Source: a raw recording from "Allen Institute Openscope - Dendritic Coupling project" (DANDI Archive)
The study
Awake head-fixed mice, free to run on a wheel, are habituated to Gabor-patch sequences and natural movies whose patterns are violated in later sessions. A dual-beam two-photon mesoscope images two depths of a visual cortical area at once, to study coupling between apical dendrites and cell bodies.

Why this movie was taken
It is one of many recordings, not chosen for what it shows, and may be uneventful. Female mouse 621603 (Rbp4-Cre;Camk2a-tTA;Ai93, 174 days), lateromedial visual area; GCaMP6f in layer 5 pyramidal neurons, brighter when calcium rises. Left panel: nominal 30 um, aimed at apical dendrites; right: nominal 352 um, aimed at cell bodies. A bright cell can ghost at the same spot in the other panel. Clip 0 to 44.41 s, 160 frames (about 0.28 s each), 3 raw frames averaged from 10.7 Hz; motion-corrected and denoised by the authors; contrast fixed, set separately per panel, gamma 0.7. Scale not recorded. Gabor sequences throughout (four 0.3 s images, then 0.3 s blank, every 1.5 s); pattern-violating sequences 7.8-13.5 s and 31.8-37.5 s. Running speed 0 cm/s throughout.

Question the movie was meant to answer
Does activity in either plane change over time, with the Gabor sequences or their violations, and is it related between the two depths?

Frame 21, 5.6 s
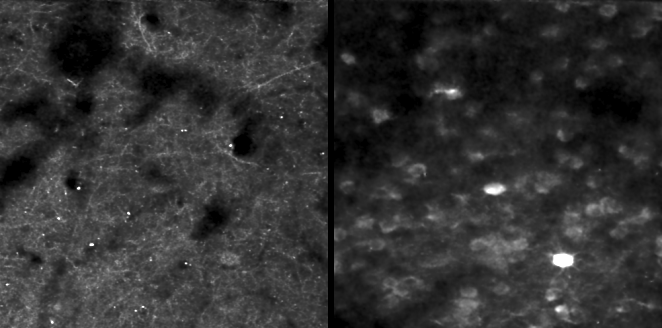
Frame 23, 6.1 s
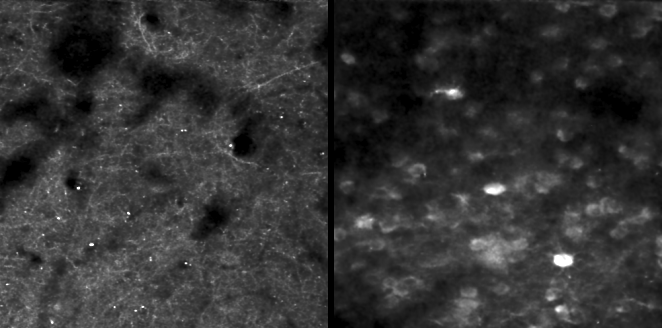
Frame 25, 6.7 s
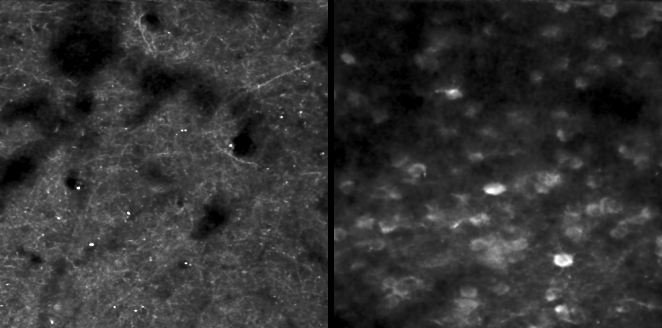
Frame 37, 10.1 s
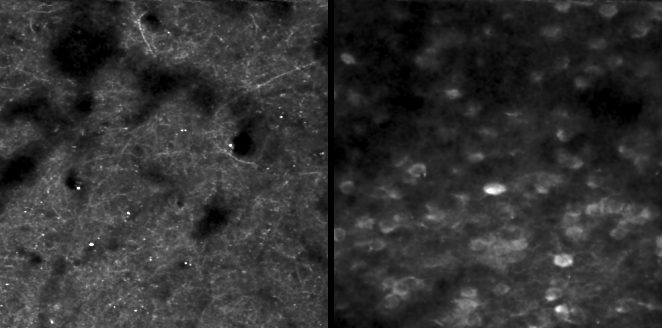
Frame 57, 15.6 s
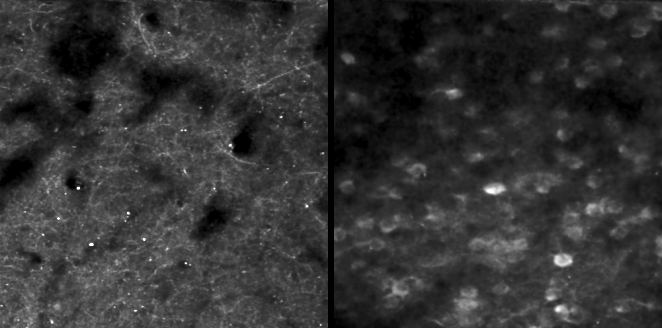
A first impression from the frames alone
A layer 5 neuron bursts late in the Gabor sequence, and all its clear bursts begin outside the violation sequences. Seen: the soma brightens near 1.7, 4.7, 31.6-31.8, 40.2-40.8 and 42.2 s, with a weaker rise at 19.0-19.3 s. Counted in 1.5 s steps from the block onset, the clear rises all start in the last part of a sequence (fourth image or blank), and the 31.6 s rise precedes the block. Known, from memory of published work with this design and to be confirmed for this session: the violation replaces the fourth image. Inference: a cell driven by the fourth image should lose its drive in violation blocks, whereas an offset or anticipatory response to the blank or next sequence should survive. With about six events and blocks covering about a quarter of the clip, having none start inside them could easily be chance.

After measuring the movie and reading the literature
A few cell flashes, mostly late in sequences
One bright deep cell flashed clearly eight times, six of them (including the five strongest) near the end of a repeating picture sequence, as an ordinary picture-driven cell could, and the lack of clear flashes during altered sequences may well be chance.

What cannot be tested comes first: the clip has no image identities or orientations, and 0.28 s per frame is about one image. The cause of the bursts and any dependence on the expected image are therefore untested.

The rises themselves are real. The soma clips at its peaks, but its unsaturated rim shows them, and image shifts never exceed 0.2 px. Six of eight clear rises, including the five strongest, start 1.15-1.45 s into the 1.5 s sequence, near the end of the fourth image and in the blank. Two do not: the listed 19 s rise starts during the third image, and a 38 s rise starts in the first or second. The listing missed one at 21 s. The top five give p 0.003 for phase, the top seven 0.04, all eight 0.07 or, with another onset rule, 0.20. These are post hoc values for one hand-picked cell.

None of the rises clearly starts in the 8 violation sequences, but random placement does that with probability 0.055-0.19. Two small bumps at the late phase lie within the second violation block, and one onset rule puts the 31.8 s rise just inside it. The cell is also silent through regular stretches such as 22-31 s.

Locking to the sequence is common in this field. By the top-five rule 12 of 52 cells lock at 1.5 s, against 1-5 at other periods; this cell ranks fifth. By an all-event rule 16 of 52 lock and this cell does not. Two other Gabor movies show more locked cells at 1.5 s than at other periods (9 of 44; 6 of 34, weak), the natural-movie control does not (2 of 59), and the last Gabor movie has too few events. This cell's late phase is less common: 1 of 11 other locked ROIs shares it.

The averaging of three raw frames cannot itself make the tightness (0.4% of simulated random runs), though it may shift phases about 0.14 s early. Denoising and the fixed 44 s excerpt could distort small rises and give a small sample; neither could be tested.

In the other Gabor session of this mouse the same soma, matched by eye, has one late and one early rise; in the natural-movie session it bursts three times. Sister papers say patch positions are redrawn daily, so agreement was not strongly expected.

Best reading, inferred: a sparse sensory-driven cell responding late to, or at the end of, the fourth image (about 60%); chance bursts remain possible (about 35%). The nearest paper opened, PMC10860604, already reports single layer 5 cells that differ between expected and violating fourth images. Little is left as new: one unproven cell in a neighbouring area.

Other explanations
1. Spontaneous or network bursts with chance phase (about 35%). For: all-event p 0.07-0.20; bursts in the natural-movie session; selection by eye. Against: tightness of the top five. Event sequences resembled each other in the rest of the field slightly more than random sets (p 0.027, uncorrected), which fits shared image content or network state equally.
2. Sensory drive that depends on the expected fourth image and is lost in violations (about 10%, counted within the 60% sensory account). For: 0 clear onsets in 8 violation sequences. Against: chance 0.055-0.19; small bumps in the second block; the cell is also silent through regular stretches such as 22-31 s; one onset rule puts the 31.8 s rise inside the block.
3. Anticipation of the next sequence (about 5%). Nothing here separates it from a delayed or offset response.
4. Display or motion artefact as the cause of the rises: rejected (unsaturated rim, shifts at most 0.2 px). The left-panel copy at the same spot (r 0.83-0.87) is best read as the flagged crosstalk; at two of the five peaks the ghost rise was small or negative (6.8 and -4.3 raw units), so this too is inferred.

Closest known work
PMC10860604 (opened, passages): nearest. Same A-B-C-D-gray design, L5 somata and dendrites, ROIs with high, null or low D-versus-U selectivity. Differs: primary visual cortex, other mice. Left as new: only one cell in the lateromedial area, with no established effect.
PMC10192216 (opened, passages): ROIs consistently responsive to Gabor sequences; mean transients at onset and offset of the whole stimulus. Same differences.
PMC10849505 (opened, passages): V1 layer 2/3, four gratings then 800 ms gray; gray-responsive cells and temporally specific activity in the gray. Differs in layer, area, stimulus.
PMC12094227 (search abstract only, not opened): ramping between images through omissions.

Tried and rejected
First ROI on the clipped core missed events; replaced by the unsaturated rim. Motion, repeated frames and whole-panel brightening (correlation 0.15-0.20) rejected. Left panel search gave only the same-spot ghost (r 0.87) and scattered r of 0.55 or less, no convincing dendrite. Session registration crashed; cell matched by eye. My earlier statement that many field cells share this late phase was narrowed: with the target removed and the a check rule, only 1 of 11 locked ROIs has mean phase 1.15-1.46; five lie at 0.02-0.08, four at 0.75-0.91, one at 0.49. The a check count of late cells did not exclude the target.
Averaging check: three-frame averaging cannot make random events this tight (0.4% of runs) but, if the stamp marks the first raw frame, shifts apparent phase about 0.14 s early.

